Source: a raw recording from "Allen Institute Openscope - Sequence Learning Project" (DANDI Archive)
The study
Head-fixed mice on a running wheel passively watched three 2 s greyscale natural movie clips (A, B, C) while a multi-plane two-photon microscope imaged four visual cortical areas at two depths each. Random-order sessions came before and after training with the fixed sequence A-B-C. The project asks whether cortical neurons come to predict a learned sequence, and whether this is common to several areas.

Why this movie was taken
It is one excerpt of many, not chosen for its content, from a training session (repeats 362-372 of 500; two earlier training sessions on record), 36 min in. Awake male mouse 683238, Cux2-CreERT2;Camk2a-tTA;Ai93, expresses GCaMP6f in upper-layer excitatory neurons (brighter when a cell fires). Lateromedial visual cortex (LM), 271 µm deep. Left: fluorescence, fixed contrast. Right: same field as dF/F against each pixel's median in this clip, black 0% to white +60%, more smoothed; flickering speckle is noise. Clip 0-59.32 s, 142 frames, about 0.42 s each (4 raw frames averaged); 1.18 µm per pixel. Clips run back to back: A starts at 2.8 s and about every 6 s after; B follows 2 s later, C 4 s later. Recorded running speed is 0 throughout. Motion-corrected by the authors; brief events are blurred, and constantly active cells look dim at right.

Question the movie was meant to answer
Which cells change brightness, when, and is there any consistent relation to the clips or their repeats?

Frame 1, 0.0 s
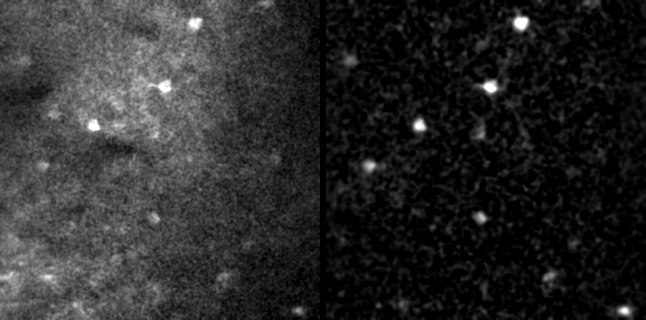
We are looking into upper-layer excitatory neurons of area LM, a higher visual area that receives strong input from primary visual cortex. At 271 µm these are probably deep layer 2/3 cells, perhaps near layer 4. Each spike opens voltage-gated calcium channels; calcium binds GCaMP6f and the soma brightens, then fades over several hundred milliseconds as calcium is cleared. Between the somata lies neuropil, the dendrites and axons whose summed signal gives the diffuse glow, while the dark gaps are probably vessels or their shadows.

The mouse is stationary and has seen A-B-C hundreds of times today. Cells tuned to image features should fire at the same moment of each six-second cycle; a learned prediction might shift or reshape that timing, although a fixed order alone cannot separate prediction from plain visual drive.

By the clip timing, B is about 1.2 s old. The network is sparsely active: three somata in the upper half and one at the lower edge stand far above their own medians, one with a short process, probably a proximal dendrite, also lit. A few others are moderately raised, and most of the field sits at baseline. Whether B drives this group, or it is spontaneous co-firing, needs the coming repeats.

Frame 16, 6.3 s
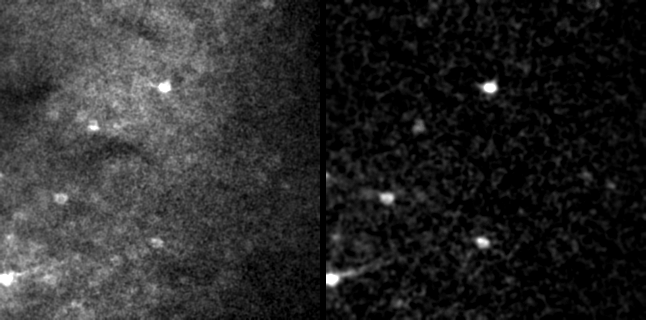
The network went nearly silent and then recruited a new sparse group, and the timing gives a first hint of clip locking. At 6.3 s clip B is about 1.5 s old, close to the phase of the first frame. The soma with the short process had faded through C and A and is bright again, making it a candidate for a feature in mid-B. The strongly active neuron below and beside it returns only weakly, and was already raised near B onset. The other two strongest cells of the first frame stay at baseline, so that group did not recur as a whole.

Other neurons join instead. One at the lower left edge lights its soma and a process of about 80 µm, probably a dendrite loaded with calcium by backpropagating spikes during a burst. In between, different cells rose singly: an upper left-edge neuron strongly 0.5 s into C, one early in A, one at B onset. One repeat cannot separate B drive from chance; in primary visual cortex too, single-cell responses to a repeated movie vary from trial to trial (PMC8397750).

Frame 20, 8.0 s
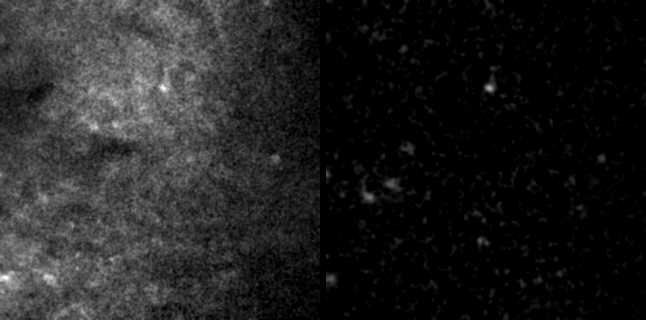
The B-phase group hands over to a weaker, different set of neurons as clip C begins at about 6.8 s. The lower-left neuron's dendrite loses most of its calcium signal in one frame while its soma fades over more than a second, as expected if thin processes, with more membrane per volume, clear calcium faster. The lower central neuron stays strong at 6.7 s, then drops by 7.2 s. The upper soma remains bright to 7.6 s, longer than a single brief burst should last with GCaMP6f, so it probably kept spiking into C and is not strictly tuned to mid-B.

Several modest responders rise at 7.2-7.6 s, including one beside the fading mid-left neuron and one just above the lower central neuron. The upper left-edge neuron also fires, 0.4 s into C, as it did 0.5 s into the previous C, so it is the first candidate for an early-C response; the others have one repeat.

At 8.0 s, 1.2 s into C, the whole field dims by two or three per cent, background included, as it did 1.3 s into the previous C. The fine texture does not blur, so a fall in neuropil activity is likelier than a focus shift, and C may set its timing.

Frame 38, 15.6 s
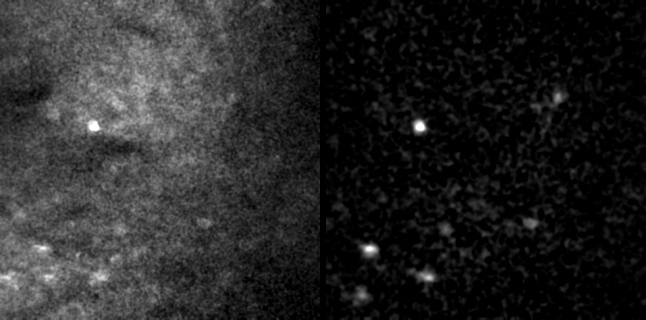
Activity passes from one small group of neurons to another across late C, A, B, C and the next A. Most of it ignores the clips, but a few cells begin to keep clip time. The left-centre soma is quiet at 9.3 s, strong from 10.1 s in A through most of B, weaker during C, then strong again 0.8 s into A. GCaMP6f should fade well within a second or two, so this cell probably fires in repeated bursts spanning clips.

Near the lower edge, adjacent somata seem to take turns from 9.3 to 11.8 s and are mostly silent by 13.0 s. The neuron with a slanted process is active early in A at 9.3 and 15.6 s, but also in B and C. Better A candidates are a modest lower-left soma, raised about 1 s into each A so far (3.8, 9.7, 15.6 s), and a neuron above it, active around each A onset (2.9, 8.8, 14.7-15.6 s). The upper left-edge neuron fires early in C again (13.0-13.5 s), its third in a row.

The soma with the short process is not raised at 11.8 or 13.0 s, which weakens its mid-B tuning. The field dims 1.1-1.5 s into C (13.9-14.3 s), near the same phase as in the two earlier C clips, although another dip at 10.5 s falls in late A.

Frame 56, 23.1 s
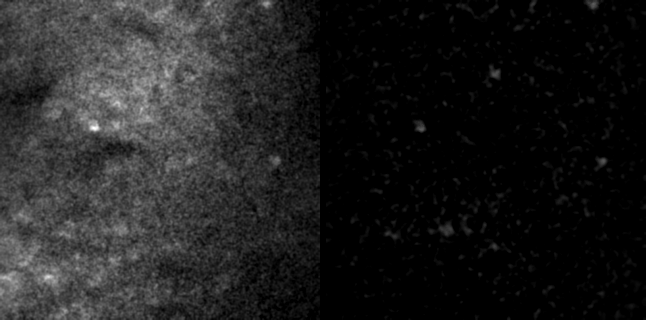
LM keeps relaying activity through small, mostly changing groups of neurons, but two cells hold their clip phase. The left-centre neuron ends its long bout during B: it is still strong at 16.8 s, faint by 18.1 s and near baseline in C. It stays low in the next A (21.9 s), so its strong early-A signal at 15.6 s probably belonged to a bout rather than an A response.

Two neighbouring lower-right somata are bright at B onset (16.8 s), but they fire in succession: the upper one saturates 1.2-1.6 s into A and is already decaying as the lower one rises. A different group lights in mid-B (18.1 s): two upper somata and two near the lower edge. All fade largely by 19.4 s, when the upper left-edge neuron peaks 0.6 s into C, its fourth C in a row; a weaker rise in the preceding B shows that it is not exclusive to C. A right-side soma then stays active from 19.8 to 22.3 s, bridging C and A. At the next B onset (23.1 s) the lower-right pair is silent.

The modest lower-left neuron rises again about 1 s into A (21.9 s), its fourth A in a row, and stays quiet in B and C. A lower-central one rises with it but persists weakly into B.

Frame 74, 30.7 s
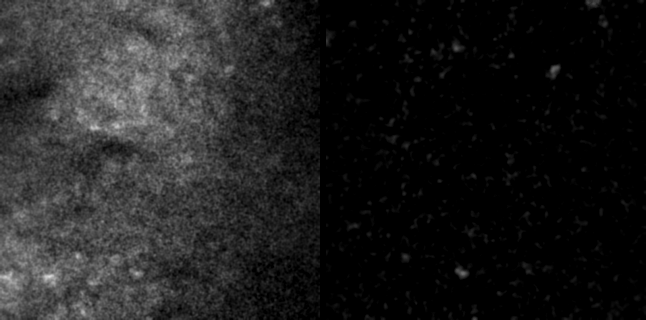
LM produces one abrupt, synchronous burst in a small ensemble early in C, then falls nearly silent. Late in B (24.4 s) only one upper soma is clearly active. By 25.2 s, about 0.4 s into C, a strong soma left of centre fires together with the upper left-edge neuron, an adjacent pair at the lower edge and several weaker cells; two weaker ones beside and below the strong soma follow by 25.7 s. These cells are spread across the field, so shared input is more likely than spread between neighbours. The left-edge neuron has now fired early in five successive C clips, so part of this burst is probably driven by C; the rest could be a spontaneous population event.

The cells shut off unequally. At A onset (26.9 s) the strongest soma is still bright, which suggests a large burst or continued firing, and a modest lower-right soma persists to 27.3 s, while most others have faded. About 1 s into A (27.8 s) the lower-left A candidate rises again, its fifth A, with the upper of the lower-right pair weakly active too. By 28.2 s only weak signals remain. At the end of B (30.7 s) a few modest somata rise, unlike the burst. The next C, starting now, is the useful test.

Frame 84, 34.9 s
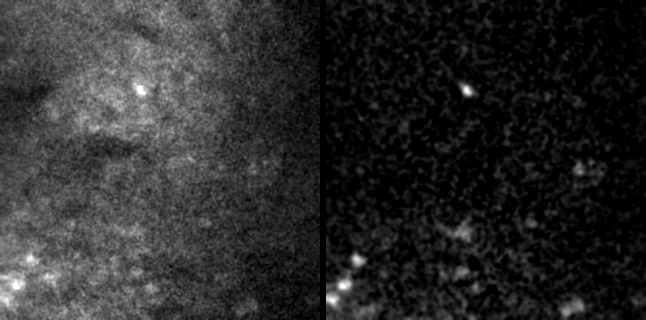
LM repeats part of its previous C burst. At 31.1-31.6 s, 0.3-0.8 s into C, a scattered group lights. The upper left-edge neuron, in its sixth C in a row, a lower-edge neuron and two weaker cells, one at upper right and one at left, were all in the last C burst; a soma near the centre and another at upper right are new. The strongest neuron of the earlier burst stays quiet, so membership varies around a core that could be driven by C. The group is much weaker by 32.0 s, 1.2 s into C, when the whole field dims as in earlier C clips.

In A, the neuron right of lower centre builds from 33.7 to 34.1 s and falls near baseline by 34.9 s, a short burst at about the phase of its earlier A events (9.7, 16.0 and, weakly, 27.8 s). The lower-left A candidate rises too, its sixth A, and a lower-right edge cell is active alongside.

At 34.9 s three neighbouring lower-left somata and one distant upper soma are bright. B is only about 0.1 s old, and one of the trio was already bright at 34.5 s, so at least part of this firing began in late A. That could reflect A's content, anticipation or spontaneous co-firing; recurrence before the next B would be needed.

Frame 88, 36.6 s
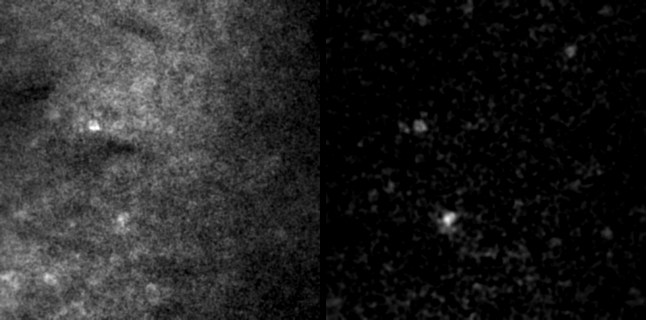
Area LM passes activity through clip B in short, staggered bouts rather than one shared response. The lower-left trio and the upper soma that led at B onset fade by 35.8 s, as expected if they stopped firing early in B. A neuron near the top edge takes over, peaking about 1 s into B (35.8 s) and near baseline by 36.6 s. A right-side soma peaks with it, and an upper-right one only at 36.2 s.

Lower-central neighbours also take turns: one compact soma rises and falls between 35.3 and 36.2 s, while a diffuse patch just above it gives way to an adjacent up-left focus that outlasts the others, probably a separate neuron. Such staggering could reflect different tuning to successive B images or spontaneous firing.

At 36.6 s a left-centre soma brightens but shows only a modest dF/F, so its median is high. The field dims slightly at the end of B without losing its fine texture, which gives no sign of a focus shift. Only B's next repeat can test this order.

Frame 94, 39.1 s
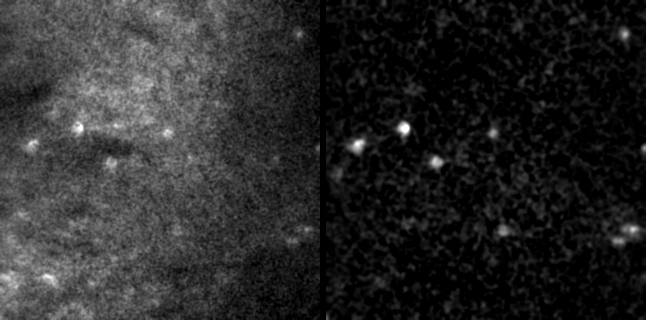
Area LM replaces its active group: one long bout runs through clip C while neurons hardly seen before join and drop out around it. The left-centre neuron of 36.6 s gives way to its close neighbour, about 18 µm to its left, which is bright by 37.0 s and stays so through C to 0.3 s into A. Two seconds without decay implies repeated spiking, not GCaMP6f lingering after one burst.

Its partners are briefer. The lower-central focus is gone by 37.4 s, when a lower-edge soma peaks early in C for the third C in a row. A right-centre soma peaks at 37.9 s. The soma just below the sustained one fires early in C, fades and recovers by 38.7 s, so it probably has two bouts.

The upper left-edge neuron, which fired in the six earlier C clips, is now silent, and most cells active here stayed near baseline until about 37 s. The mouse is not running and the field has not moved sideways; a change of internal state or a small axial shift could explain the switch.

Much of this group predates A: a far-left soma builds from 38.3 s and an upper-right one appears by 38.7 s. One of a lower-right pair lit at 39.1 s had already peaked at 37.4 s, so it is not specific to A.

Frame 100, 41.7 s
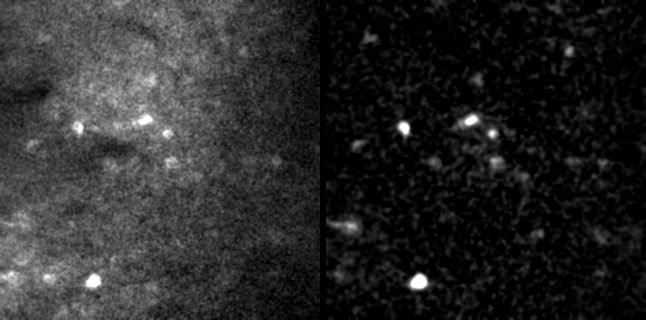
Area LM carries its active cells across the A-to-B boundary, then adds a new strong pair in early B. The left-centre neuron dips at 40.0 s, then brightens again through 41.7 s, 0.9 s into B. Its activity now spans most of 37.0-41.7 s, across C, A and B, so renewed bursts fit better than one feature. Its far-left neighbour drops at 39.5 s, more than the slight field dimming can explain, then rebounds to peak at 40.4 s in late A and is faint by 41.7 s, so it probably fires two bursts.

Two adjacent upper somata take turns at 40.0-40.4 s, then fade. The lower-left neuron that rose in the six earlier A clips, and the lower-right one often active with it, stay silent in this A, so the change of active group is not confined to C.

A lower-edge neuron appears at B onset, saturates the display by 41.2 s and stays high. An upper-central soma with a short slanted process, probably a dendrite, rises with it. B could drive this growth, but the lower-edge cell's start looks too early for a purely visual response. The previous B's order is not repeated: no strong lower-left trio leads, and no top-edge cell dominates at 1 s. Ongoing or state-dependent firing therefore remains likely.

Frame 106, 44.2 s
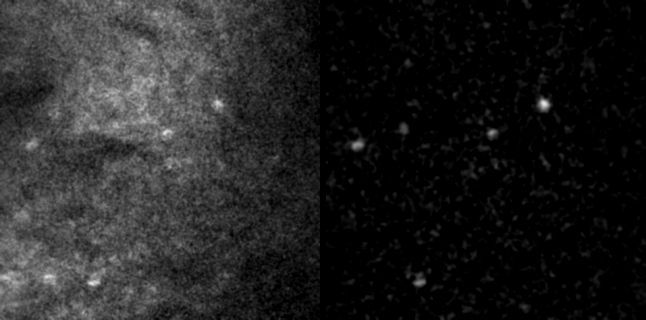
Area LM keeps two neurons active from B well into C while weaker partners come and go. The left-centre cell stays bright to 43.8 s, so its bout, begun around 37.0 s, has outlasted a full six-second cycle; repeated bursts at a raised firing rate fit better than one clip feature. The lower-edge neuron drops after 41.7 s but recovers at 43.3 s, 0.5 s into C, so it probably fired again. Both fall sharply at 44.2 s, 1.4 s into C. The field dims then as in earlier C clips, but only by about 3%, too little to account for their loss.

The upper-central soma and its process fade late in B. Below them, one soma peaks at 42.5 s, and two lower-right cells are brief, one outlasting the other into early C. A small soma near the upper-central cell falls silent, then returns by 43.8 s. A far-left neuron rises from 43.3 s, earlier in C than its previous build-up, so its timing is not fixed. An upper-right neuron appears abruptly at 43.8 s, 1.0 s into C; it was also raised, more weakly, 1.1-1.5 s into the previous C, so it is a candidate for a feature in mid-C.

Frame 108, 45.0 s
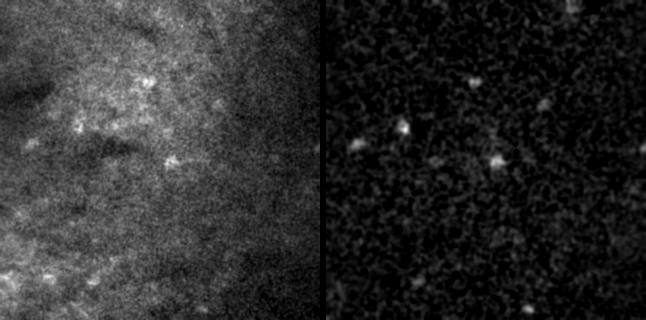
Area LM changes its active group in late C, before clip A can explain most of it. The upper-right neuron that appeared abruptly at 43.8 s loses most of its signal by 44.6 s, and a central soma fades with it, as expected after short bursts. Meanwhile a second central soma just below rises at 44.6 s and strengthens by 45.0 s. A left-centre soma, probably the long-active cell that collapsed at 44.2 s, also climbs, so its firing likely resumed. Both rises begin while the field is still dim, so they are not just recovery of brightness. The far-left neuron reaches its low at 44.6 s, after the field has begun to recover, and brightens again by 45.0 s, so it too probably fired anew.

A is only about 0.2 s old at 45.0 s. An upper soma and others at the top and right edges appear only now, probably too early for a purely A-driven response. Late C drive, anticipation or spontaneous firing all fit.

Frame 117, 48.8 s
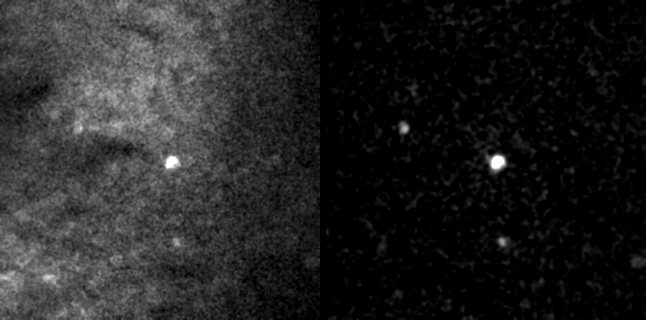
Area LM keeps firing in short bouts, and a central neuron produces the strongest event just as B ends. That neuron fades early in A (45.4 s), is near baseline at 46.3 s and through most of B, then is strong by 48.4 s, 1.6 s into B, and saturates the display at 48.8 s, implying a fresh, probably large burst. C is only starting, so the spikes came in late B. B's content, anticipation of C or spontaneous firing could all explain this.

A second soma just above it is strong in late A (46.3 s) and stays active to 47.5 s, then is gone by 48.8 s, so it crosses the A-to-B boundary. A lower-edge neuron does the same, strong at 46.3-46.7 s. The upper soma peaks 0.6 s into A, vanishes by 46.3 s and returns more weakly early in B, weakening a purely A-driven reading. A right-edge cell is raised about 0.6 s into A and again in early B. The left-centre cell also disappears and returns, peaking around 47.5-48.0 s. It was active in the previous B too, but not in every earlier one, so renewed bursting fits better than B tuning.

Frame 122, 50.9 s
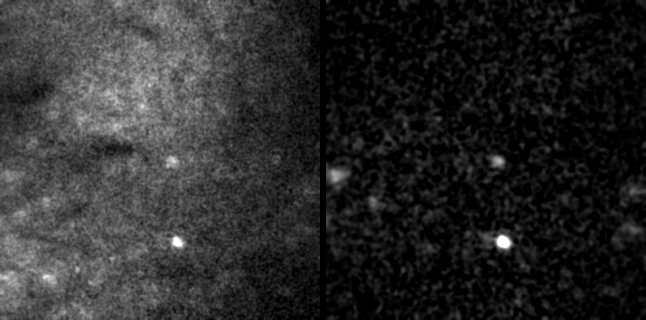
Area LM hands its strongest firing from the central neuron to a lower-central one during clip C. The central cell declines from 48.8 to 50.1 s, as expected for calcium clearance after the large burst in late B. It then holds a modest signal to 50.9 s, so a few later spikes probably slow its return to baseline.

The lower-central neuron is modestly raised at 48.8 s, silent by 49.6 s, barely visible at 50.1 s and saturated by 50.5 s. Such a jump implies a fresh burst about 1.5 s into C, before A begins. A near neighbour on its left leads it at 50.1 s and fades as it rises, so the two fire in succession rather than together.

A lower-left soma appears 0.4 s into C and mostly fades by 50.5 s, making it a possible early-C responder. A left-edge soma appears only at 50.9 s, too early for a response to A. Late-C content, anticipation or spontaneous firing remain possible for these late risers.

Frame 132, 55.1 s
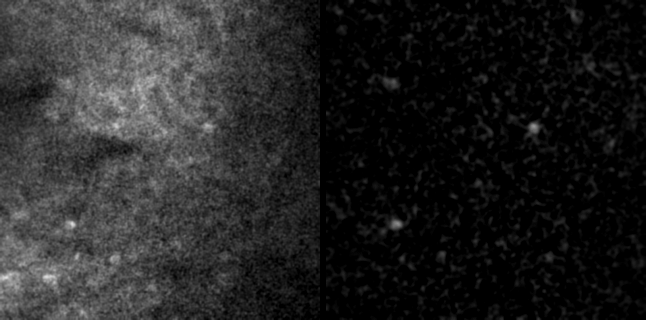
Area LM falls almost silent at the A-to-B boundary, then one lower-left neuron fires the interval's strongest burst. The lower-central cell's late-C burst clears through A: it is still strong at 51.7 s, weak by 52.2 s and gone by 53.0 s, a largely smooth decay that needs little further firing. Meanwhile a few somata around the centre and upper right show modest early-A signals, among them a right-edge cell that was also raised about 0.6 s into the previous A, and by 52.2 s an upper soma has joined. At 53.0 s all are near baseline without obvious field dimming, so this looks like a genuine lull.

The lower-left neuron goes from baseline to saturation between 53.0 and 53.4 s, about 0.6 s into B, holds at 53.9 s, then fades to a modest signal by 55.1 s. This fits one brief burst plus GCaMP6f decay, and its timing allows B drive, but with one occurrence spontaneous firing is equally possible.

The soma right of centre that was active in A returns at 55.1 s, too soon after C's onset to be mainly C-driven, so its firing is not confined to A.

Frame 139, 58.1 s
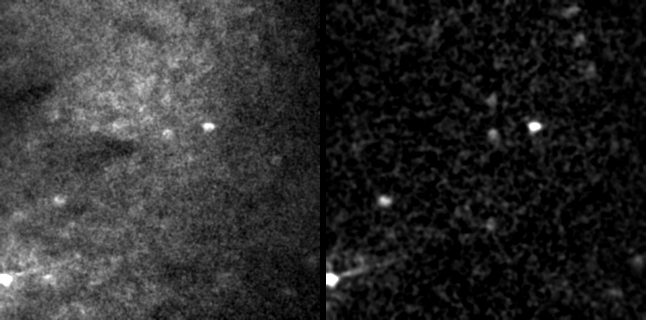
Area LM builds from a near-quiet late C to two strong bursts during A. The lower-left neuron's B burst finishes decaying by 56.0 s, as expected from calcium clearance. Late in C a lower-edge soma fires briefly (56.4 s, gone by 57.2 s), while the soma right of centre stays modestly active, then saturates about 0.7 s into A (57.6 s). It was also active in the previous A, which makes it a candidate, but its firing through C shows that A does not simply switch it on.

The lower left-edge neuron rises at 57.6 s and saturates at 58.1 s, when its long dendrite also lights, probably through backpropagating spikes. This looks like the neuron whose dendrite lit in mid-B at 6.3 s, so its large bursts are not tied to one clip. A lower-left soma builds alongside it, where one also lit at 6.3 s, so the two may share input. An upper-central soma peaks briefly at 57.6 s. Lower-right cells are raised at 57.2-57.6 s, but a match to the earlier pair is uncertain. The right-edge cell is raised early in A for a third successive A, a modest candidate since it also fired in one B. The strongest bursts show no consistent clip phase.

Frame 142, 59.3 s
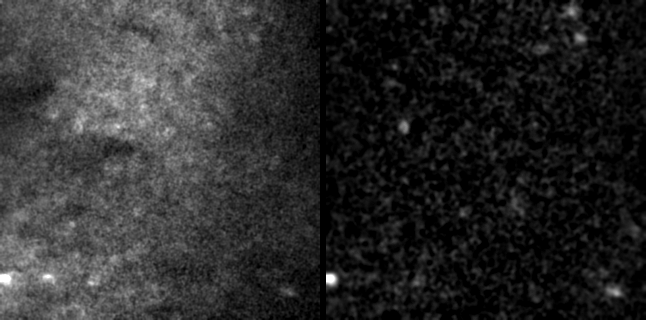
Area LM lets its A-phase bursts decay while one neuron stays strongly active into clip B. The soma right of centre fades from saturation to near baseline by 58.9 s, and the lower-left soma is almost gone by 58.5 s, as expected after brief firing. The lower left-edge neuron's dendrite shortens at 58.5 s and is dark by 58.9 s, while its soma still saturates the display at 59.3 s. This repeats the fast dendritic clearance seen near 6.7 s; the soma's slower loss, perhaps with a few further spikes, could explain the rest.

A lower-right soma builds from late A into B, so B alone did not start it. A left-centre soma appears only at 59.3 s, about 0.4 s into B; B drive is possible but untested.

Over ten cycles most strong bursts ignored the clips, but not all cells did. The upper left-edge neuron fired early in each of the first six C clips, a modest lower-left neuron rose about 1 s into each of the first six A clips, and both then fell silent as the active group changed near 37 s. The whole field also dipped 1.0-1.7 s into nine of ten C clips. This locking fits visual drive; with a fixed order it cannot show whether prediction contributes.

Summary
Upper-layer excitatory neurons in LM fire sparsely; spikes admit calcium, GCaMP6f brightens, and the signal fades as calcium is cleared. Over ten A-B-C cycles only a few somata were strongly active at any time. The active group changed in two ways: gradually from cycle to cycle, and abruptly near 36-37 s, when most cells of the first six cycles fell silent and a largely new group took over. A synchronous ensemble in early C (25.2-25.7 s) partly recurred at 31.1-31.6 s, without its strongest cell. One left-centre neuron was active for most of 37.0-43.8 s, longer than a full cycle, so it probably fired repeatedly. Others gave brief bursts with smooth decay: a central cell in late B (48.8 s), a lower-central one in late C (50.5 s), a lower-left one in B (53.4 s) and a lower left-edge one in A (58.1 s). Near-silent intervals, as at 28.2 and 53.0 s, separated some of these events.

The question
The movie answers partly, and yes for a minority of cells. An upper left-edge neuron fired 0.2-0.7 s into each of the first six C clips, with weaker rises in two B clips. A modest lower-left neuron rose about 1 s into each of the first six A clips and in no other clip. Both were silent afterwards. Less regularly, a neuron right of lower centre fired in four A clips up to 34 s, a lower-edge neuron in three successive C clips (25-37 s) and a right-edge neuron in the last three early A clips. Most of the strongest bursts, including the long left-centre bout, kept no clip phase. The whole field also dimmed by 1-3% about 1.0-1.7 s into nine of ten C clips, without blurring, so neuropil activity probably follows the clips. In a later random-order session from the same field, the field signal also changed with the clips and stayed nearly flat on grey. Fixed order cannot separate prediction from visual drive, and why the locked cells stopped is unknown.

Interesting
First, the switch near 36-37 s. Groups active in different cycles resembled one another before it and among most cycles after it, but not across it. Two left-centre neurons about 18 µm apart show it: one prominent at 0-18 s, its left neighbour from 37 s. The mouse was not running, and neither sideways position nor the texture between active cells changed much. A change of internal state is possible, but I cannot exclude a small axial shift; pupil size and the other depth would test it.

Second, the lower left-edge neuron's dendrite, about 80 µm long, lit in large bursts at 6.3 and 58.1 s and darkened before its soma. Backpropagating spikes with faster dendritic clearance are likely, though local dendritic events could contribute. Faster imaging of both compartments would show which leads.

Third, a lower-left soma is bright in raw fluorescence throughout with little dF/F (at most about 11%). It could be tonically active, or simply rich in indicator or unhealthy. I cannot tell; targeted electrical recording and later histology could.

